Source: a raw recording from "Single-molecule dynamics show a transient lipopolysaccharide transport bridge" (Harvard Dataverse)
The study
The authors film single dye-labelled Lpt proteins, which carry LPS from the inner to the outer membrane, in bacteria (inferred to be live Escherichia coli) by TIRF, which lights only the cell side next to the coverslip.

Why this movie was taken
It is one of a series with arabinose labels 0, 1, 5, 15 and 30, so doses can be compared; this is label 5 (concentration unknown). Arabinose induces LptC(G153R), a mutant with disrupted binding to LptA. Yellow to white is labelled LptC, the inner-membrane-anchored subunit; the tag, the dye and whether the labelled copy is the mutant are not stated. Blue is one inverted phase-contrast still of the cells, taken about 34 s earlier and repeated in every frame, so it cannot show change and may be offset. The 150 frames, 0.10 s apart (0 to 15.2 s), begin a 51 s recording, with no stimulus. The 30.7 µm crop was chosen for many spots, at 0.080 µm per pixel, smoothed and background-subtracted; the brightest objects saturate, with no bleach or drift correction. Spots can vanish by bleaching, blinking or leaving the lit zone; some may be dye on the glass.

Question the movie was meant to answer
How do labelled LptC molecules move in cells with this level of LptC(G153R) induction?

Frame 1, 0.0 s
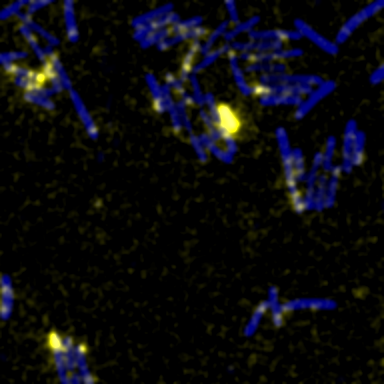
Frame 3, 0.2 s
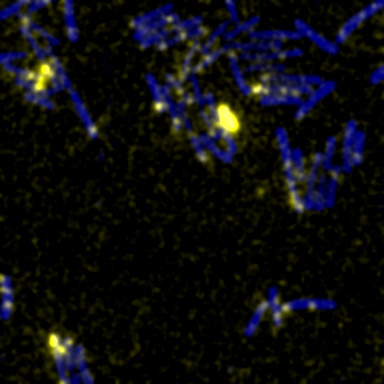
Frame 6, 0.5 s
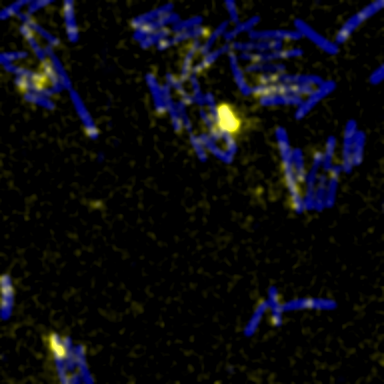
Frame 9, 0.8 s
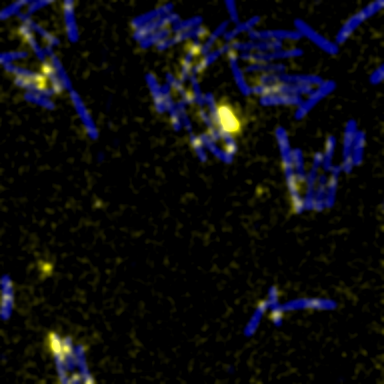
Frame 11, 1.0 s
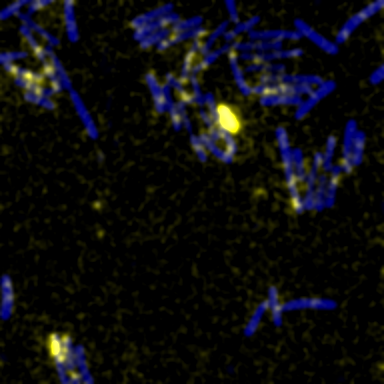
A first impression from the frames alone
LptC behaviour may differ between cells, with one cell dominated by travel and another by fixed sites. Frames: in the isolated rod, LptC foci repeatedly shift about 0.6-1.1 µm along the cell. In the V-cluster outer left rod, signal is dominated by a few places that light repeatedly in place, including a mid-rod site lit in most frames to 9.6 s and again at 15.2 s. Knowledge: arabinose promoters in E. coli can respond all-or-none at sub-saturating inducer, unless the strain is engineered otherwise. Inference: the mixture of confined and mobile LptC at an intermediate dose label may partly be a mixture of cells with much or little LptC(G153R), not the same competition in every cell. If so, averaging over cells would hide two populations and mimic a graded dose response. With only two easily read cells, dye density and crowding are rival explanations.

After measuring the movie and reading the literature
No shown split between mobile and fixed cells
Two bacteria that seemed to move a transport protein differently show both kinds of motion and mainly differ in how many glowing molecules are visible, and in three films at this dose no repeatable difference between cells was found, although small differences would have been missed.

The deciding tests for this idea, per-cell expression of the mutant, the strain's identity and the full 51 s recording, could not be run. What follows concerns motion only.

LptC sits in the inner membrane and loses mobility when it joins a bridge to the outer membrane. The first reader saw one rod whose LptC travelled and one whose LptC stayed at fixed places, and proposed that arabinose had switched the mutant on in some cells only.

Part of this is in the pixels. The V rod's mid-rod site holds a spot in 80 of the first 95 frames, 4th of 52 cells for site persistence. The isolated rod shows shifts up to 1.1 um, and its net displacements are larger (p=0.022). But the pair was picked for contrast, and 33 of 780 pairs in the movie differ as much. The isolated rod is empty in 52% of frames, with 0.6 spots per frame against 4.2, and has stationary episodes of its own; the V rod has 5 movers in 45 tracks. Steps, radius of gyration and correlation decay do not separate them.

Is mobility a property of the cell? In the main movie net displacement has a small between-cell component (0.047, p=0.020, uncorrected), but it is absent in both other dose-5 movies (p=0.69, 0.66). Step size gives a nominal p=0.038 in one of those. The correlation decay shows no cell-specific part over 105 cells in three movies: covariance -0.0004, CI -0.0039 to 0.0031. Simulated 0%/50% mixes average 0.0068; 25%/75% is partly excluded and 25%/50% not. The simulation assumes kinetics, and neither method orders the doses, so only strong splits at this dose are spoken to. One dose-15 movie does show a split-half correlation (rho 0.38, p=0.004).

Density explains much of the fixed-site impression: site persistence follows spots per frame (rho 0.58-0.90, three movies). It does not explain all: matched simulations reach 59 frames at most, not 80, and density raises rather than lowers net displacement. A long-lived confined molecule, a relit site or stuck dye is also needed, untested.

Excerpting matters: these are 15 s, spot-rich, smoothed crops; TIRF projects one cell side, so spots leaving the lit zone look like relighting; the V segment may be two cells.

Mixed induction with native arabinose uptake is known (PMC5697766, PMC3711423). The source paper was unreadable. I hold a sampling and density account, plus one odd site, at about 75%.

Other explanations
(1) All-or-none arabinose induction making two populations, about 5%. FOR: known for PBAD with native araE; main-movie net-displacement component. AGAINST: no repeat in the two other dose-5 movies, no split-half signal. The deciding tests - an expression reporter per cell, strain identity, the full 51 s - cannot be run here. A 25%/75% split is only partly excluded (about half of simulated cohorts exceed our upper limit) and 25%/50% is not excluded. (2) Persistent site is stuck dye or an aggregate: spots off cells exist; it lies on the rod in the averaged image; not separable, perhaps 15% for this site. (3) A genuinely long-lived confined LptC or recurring complex site in the V rod: compatible with occupancy above the density-matched simulation; one site, cause untested. (4) Linking errors and crowding: contribute; steps are 0.20-0.22 um at every dose and off-cell spots give 0.12-0.20 um, so steps hardly separate confined from moving. (5) The V rod is two cells: plausible.

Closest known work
Nearest opened: PMC5697766 (passages read): araE is all-or-none in wild-type E. coli, so arabinose gives a heterogeneous population; BW27783 induces uniformly. Same: the premise. Differs: no imaging of protein motion. PMC3711423 (passages read): single-RNA counting in live E. coli; arabinose intake causes cell-to-cell diversity in PBAD output, and it cites Siegele and Hu 1997 on mixed populations. Differs: RNA number, not Lpt mobility. PMC8120034 (passages read): Shewanella single-molecule tracking with uniform arabinose-driven sfGFP; other organism, regulator and protein. PMC7237710 (opened): no match for G153R or arabinose. PMC9972910, PMC4986956 (not opened; abstracts): Lpt genetics. What would be new is per-cell LptC mobility split by induction; it is not shown here.

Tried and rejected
Threshold 9 linked noise off cells; raised to a fixed off-cell false rate. Early segmentations over-cut or merged cells; Laplacian ridges used. Results that go against my reading, all uncorrected: step-size intraclass correlation 0.055, p=0.038 in dose-5 movie other2 (0.048, p=0.038 after adjustment) and 0.033, p=0.066 in main (p=0.159 adjusted); 0.032, p=0.050 at dose 1 (p=0.120 adjusted); confined-fraction correlation 0.043, p=0.036 at dose 1; net displacement 0.047, p=0.020 in main; dose-15 covariance 0.0089, CI 0.0028-0.0158. Confined-fraction correlation in main -0.006, p=0.59. Neither steps nor correlation decay orders the doses (decay 0.43, 0.35, 0.41-0.44, 0.46 for 0, 1, 5, 15), so sensitivity rests on simulation with assumed kinetics, and real split halves are noisier than simulated ones. Glass-spot control for correlation decay was weak: one spot decayed slowly as expected, the other had no usable fluctuation. Earlier density simulations were at 2.4 spots/frame, not matched; repeated matched.

